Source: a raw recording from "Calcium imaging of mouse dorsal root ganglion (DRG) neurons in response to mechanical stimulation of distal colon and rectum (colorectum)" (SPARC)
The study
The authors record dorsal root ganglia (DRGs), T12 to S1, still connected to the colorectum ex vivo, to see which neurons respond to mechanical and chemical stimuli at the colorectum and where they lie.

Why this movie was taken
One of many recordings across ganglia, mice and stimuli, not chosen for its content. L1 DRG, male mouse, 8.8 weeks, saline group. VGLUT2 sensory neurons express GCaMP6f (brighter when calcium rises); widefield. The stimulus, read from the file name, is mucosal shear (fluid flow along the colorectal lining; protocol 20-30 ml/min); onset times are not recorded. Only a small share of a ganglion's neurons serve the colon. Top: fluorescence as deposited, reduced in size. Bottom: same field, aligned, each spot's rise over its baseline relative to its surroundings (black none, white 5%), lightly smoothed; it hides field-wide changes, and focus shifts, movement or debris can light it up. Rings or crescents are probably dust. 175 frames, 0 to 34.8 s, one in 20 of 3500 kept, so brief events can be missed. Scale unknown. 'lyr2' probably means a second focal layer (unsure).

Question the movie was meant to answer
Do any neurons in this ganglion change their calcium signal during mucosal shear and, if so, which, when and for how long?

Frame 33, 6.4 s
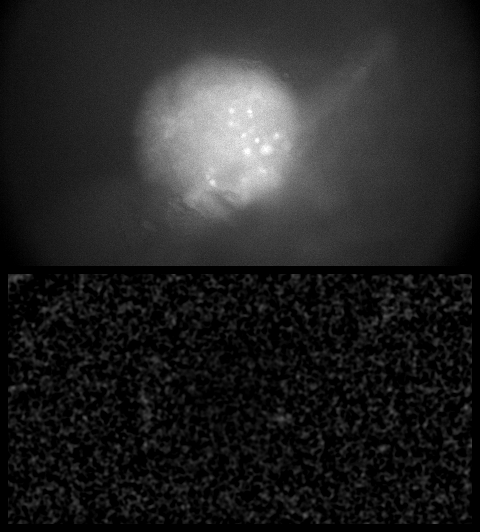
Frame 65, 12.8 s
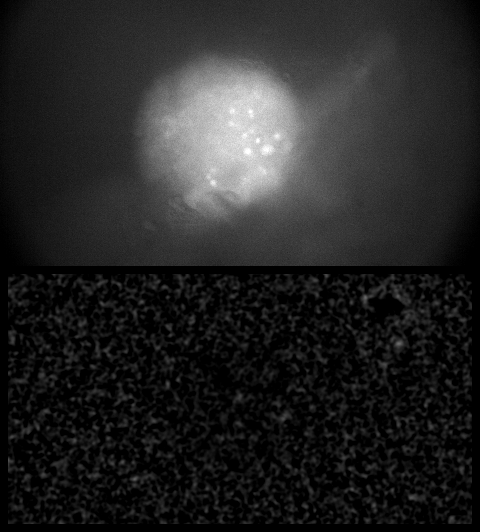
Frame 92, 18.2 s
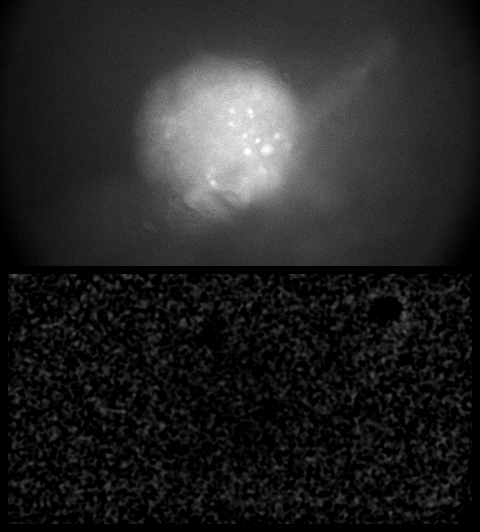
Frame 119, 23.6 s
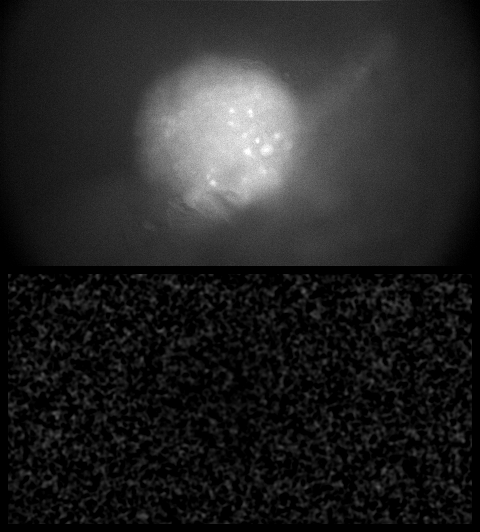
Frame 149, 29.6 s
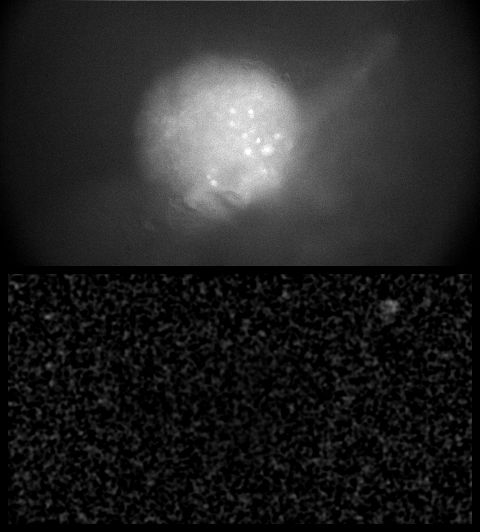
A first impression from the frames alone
Somatic firing falls on either side of the pulsating window (about 5.6-31 s), so flow may have quieted the neurons or defocused them. In the kymograph the strand's far end stays raised until about 6.2 s. It then flickers, goes dark from about 9 to 19 s, pulses until about 31 s and returns to the raised state. All clear somatic transients occur outside this window: 1.6 to about 6.5 s, and from 32.6 s on. The last early signal disappears between 5.8 and 6.4 s, as the strand state flips. The summary suggested that the slides near 1 and 31 s mark flow on and off. Pulsation is a more direct sign of a pump, and would put flow at about 6-31 s. The early transients would then precede flow and the late ones follow its end, either as off-responses or as ongoing firing that returns. Against this, pulsation may come from bath perfusion, and a focus change during the window could hide the cells. The matching mechanical states at both ends make a focus explanation realistic.

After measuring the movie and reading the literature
Quiet stretch in ganglion not explained by flow
In this recording the clear nerve-cell calcium flashes fall before or after a stretch when the tissue pulses, but the cells stay in focus, one more cell may flash weakly during it, and in a repeat recording two of the same cells flash while flow is probably on, so there is no good sign that flow silences or hides them.

Two decisive tests could not be run: there is no valve log and no full-rate file, so flow timing is inferred throughout.

The question is whether neurons in this L1 ganglion fall silent, or go out of focus, while the tissue pulses from about 6 to 31 s. In the main movie, none of five clear transients in four cells starts in that window. The gap is not absolute. At a lower threshold one of seven events falls inside it, at 22 s. That spot is a proven responder, rising about 8% in the same-layer distension movie, and it also peaks near 14 s here, but at 2.4% with motion correlation it remains a candidate. Chance depends on counting: unlikely for five independent events, about 15% for two clusters.

The cells are not visibly hidden. Contrast of 21 bright spots stays within 1% through the window, and texture around four responders is as high there as at any time. Injected 3-4% transients are recovered well, 2% ones poorly, so weak firing could escape.

The pulsation window is probably not the flow period. The source drives flow from hydrostatic columns through solenoid valves, not a pump. In the second shear run of this ganglion the slide near 1 s and the stop near 31 s recur, yet pulsation starts at 16 s instead of 5.6 s. A programmed flow from about 1 to 31 s fits both. The strand's flip at 6 s argues the other way.

The best evidence is from the same cells. In that repeat, cell E fires at about 19-20 s, during pulsation, in raw and aligned data with little motion correlation. Cell A rises at 6-8 s, and weakly at 28-31 s. Two of three detected events in the repeat start during pulsation. Cells C and F were not seen to fire there, so this covers two of four cells, one securely.

The best account is sparse firing whose early burst coincides with likely flow onset. Low-rate shear firing and large movements are described by the authors, and the nearest opened paper shows sparse shear responses in lumbosacral ganglia. Part of the early cluster may be motion, since it begins with a slide and texture around A falls then. The strand end and spots B and D are not evidence of firing.

Off-responses of C and A after 31 s remain possible but did not repeat in either cell. Display processing did not create the pattern, because it was re-measured in the top panel, but 8-bit reduction and frame skipping could hide weak events.

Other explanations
1. Flow on from about 6 to 31 s and quieting neurons, about 5%. For: no clear event in the window, matching strand states at both ends. Against: lyr1_2 events during pulsation and likely flow; pulsation onsets differ by 10 s while the end agrees; the source describes hydrostatic columns and valves, not a pump.
2. Defocus hides the cells, about 5%. Against: 21-spot contrast and texture near four cells do not fall in the window. A small axial shift affecting only dim, deep cells is not excluded.
3. Some 'transients' are motion artefact, about 15%. For: the early cluster starts with a slide of up to about 0.8 px; local texture around A falls then; negative-going control events occur (1 at the strict and 4 at the lower threshold). Against: A, C and E survive motion regression. Spots B and D and the strand end should not be counted as neurons firing.
4. Off-responses after flow ends, about 10%, compatible with the best explanation. For: C at 33.0 s and A at 34.2-34.4 s follow the 31 s slide; a weak spot in lyr1_2 at 32-34 s (below the detector threshold). Against: A is low at 32-34 s in lyr1_2 (-0.2 to -0.3%) and C showed no peak there, so neither cell repeats; the record ends at 34.8 s.
5. Pulsation comes from bath perfusion or a pump, low. Against: it stops near 31 s in both L1 shear runs. Flow-driven wall oscillation, dripping or contraction are untested.

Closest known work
Nearest, opened: PMC6513768, same group: GCaMP6f in intact lumbosacral DRG attached to colorectum, 100 frames/s, valve-controlled columns, 5 s distension steps, shear 20-30 ml/min; sparse afferents with few spikes, a typical shear response in Fig. 3C. Differs: L5-S1, 27 s recordings, no comparison of firing with tissue pulsation.
Opened: PMC7991386: source methods, motion and low-rate shear firing; no quieting or off-response in what was read.
Not opened: PMC3791392 (stretch-activated firing at colonic spinal afferent endings); PMC6288476 (review of colorectal spinal afferents). Searches for off-responses and for self-excited oscillation of perfused gut gave no direct match.
Left as new: little; only the same-field comparison of pulsation timing in two L1 shear runs and an untested possibility of off-responses.

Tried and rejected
Phase-correlation registration gave half-pixel jumps, so a ganglion-weighted gradient registration was used; jumps persist in S1 and lyr2_1, whose fast motion is not interpreted. Defocus was tested three ways (Laplacian, spot contrast, local texture). Detector blindness was tested by injection and false events by negative-going controls. Spot D and the strand end were dropped as neurons because they follow displacement. A lyr1_2 cell at 116,187 was first taken for F and rejected after registration; it also correlates with motion when aligned (0.25, 0.49). A peak of C at the last release in lyr1_1 distension was not used because it coincides with a step of over 1 px.
Could the processing have made the pattern? The bottom panel normalises to surroundings and smooths, so I re-measured the top panel raw and aligned. 8-bit reduction, widefield blur and keeping 1 frame in 20 can hide weak or brief events inside the window; they cannot make E's 1.5% rise in lyr1_2, present in raw data.

